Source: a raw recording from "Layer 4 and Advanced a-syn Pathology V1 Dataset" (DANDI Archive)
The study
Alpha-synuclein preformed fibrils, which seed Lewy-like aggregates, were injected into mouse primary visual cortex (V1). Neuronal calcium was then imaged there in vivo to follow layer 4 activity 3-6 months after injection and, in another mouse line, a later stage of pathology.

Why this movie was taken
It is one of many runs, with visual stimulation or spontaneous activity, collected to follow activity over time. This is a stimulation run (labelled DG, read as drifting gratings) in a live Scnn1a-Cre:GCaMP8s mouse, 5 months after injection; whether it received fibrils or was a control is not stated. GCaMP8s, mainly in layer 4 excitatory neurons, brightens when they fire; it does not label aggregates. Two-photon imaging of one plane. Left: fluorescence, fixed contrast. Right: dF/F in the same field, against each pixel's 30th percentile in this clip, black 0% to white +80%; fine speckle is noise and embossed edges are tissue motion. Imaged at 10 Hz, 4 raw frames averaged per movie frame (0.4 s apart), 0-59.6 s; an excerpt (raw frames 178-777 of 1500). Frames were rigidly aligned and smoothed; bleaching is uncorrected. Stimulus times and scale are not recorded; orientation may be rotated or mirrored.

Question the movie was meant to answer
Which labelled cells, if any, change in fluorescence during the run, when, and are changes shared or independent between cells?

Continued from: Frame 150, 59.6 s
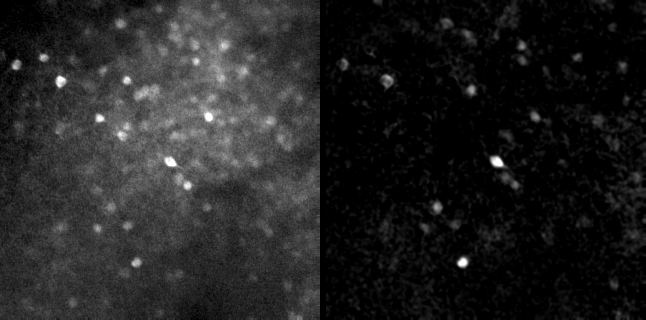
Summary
Layer 4 excitatory neurons receive thalamic visual input and relay it mainly to layer 2/3. Spiking admits calcium, which brightens GCaMP8s until the cell clears it. Throughout this minute, a changing minority of neurons fired strongly in bouts lasting from under a second to several seconds, with no population-wide burst of somatic activity. At 0.0 s, a few scattered cells were raised. At 5.2 s, upper-left, upper-edge and lower-left neurons shared an onset but dimmed at different times. Firing then passed among centre-right, touching-pair and upper-left cells from 8 to 24 s, with long bouts in several right-hand cells. A broad overlap at 27.2 s was assembled from staggered starts, and a real lull followed near 36.0 s. The clearest shared onset came at 48.0-49.2 s, again with separate endings. A bright centre-right soma was active in repeated bouts from about 44 to 58 s, and central and lower-central neurons were intense at 59.6 s. Neuropil signal swung by up to about 15% across the whole field. Only some of these swings came with blurring (clearest at 4.8 s), so focus does not explain most of them.

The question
Partly. Many labelled somata change, on mostly independent schedules: the typical correlation between two cells is near zero, and the touching pair's is 0.08. The pair's active member is well above its partner at 0.0, 15.2 and 23.2 s, and again at 52.0 s. The lower-central and central neurons are strong only in particular periods, including 59.6 s. Sharing is clearest at 48.4-49.2 s, when about 14 of 83 responsive cells followed joined, against about five expected by chance. It is weaker at 5.2 s, and the 27.2 s overlap is no more than chance would give. Blur and rims, as at 4.8, 22.4, 23.6-25.2, 42.4 and 47.6 s, make weak or simultaneous changes there insecure. Without stimulus times, grating-driven and spontaneous firing cannot be separated, and nothing here identifies an effect of alpha-synuclein.

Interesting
1. Touching somata fire separately, and strong activity switches between them by 24.4 s. Neighbours may differ in tuning or input, as expected in mouse V1's largely mixed, only weakly clustered tuning map [PMC4974656]. I am fairly confident of the independence, but not of its cause. Tuning curves from aligned stimuli, with neuropil-corrected traces, would test it.

2. Dendrites brighten with their somata and then fade first. This is clearest in the far-left cell, whose dendrite is gone by 7.6 s while its soma keeps about two thirds of its peak. The upper-left neuron at 5.2 and 27.2 s fits, but its soma is clipped at the top of the scale. Back-propagating spikes probably load thin processes, which clear calcium faster. My confidence is moderate, because focus shifts can hide a dendrite. Fast multi-plane imaging, with a calcium-insensitive structural marker, would separate these explanations.

3. Neuropil rises and falls together across the field, often with focus unchanged, as at 2.8 s. In other work, mouse V1 neuropil is highly coherent across the cortical surface [PMC5519560]. Swings of similar size occur in a spontaneous run from this mouse, so they are not by themselves a sign of grating drive. The shared onsets at 5.2 and 48 s also follow tissue movement, so arousal or locomotion may set excitability, but my confidence in that is low. Stimulus, pupil and running records, plus a static reference marker to correct axial motion, would test this.

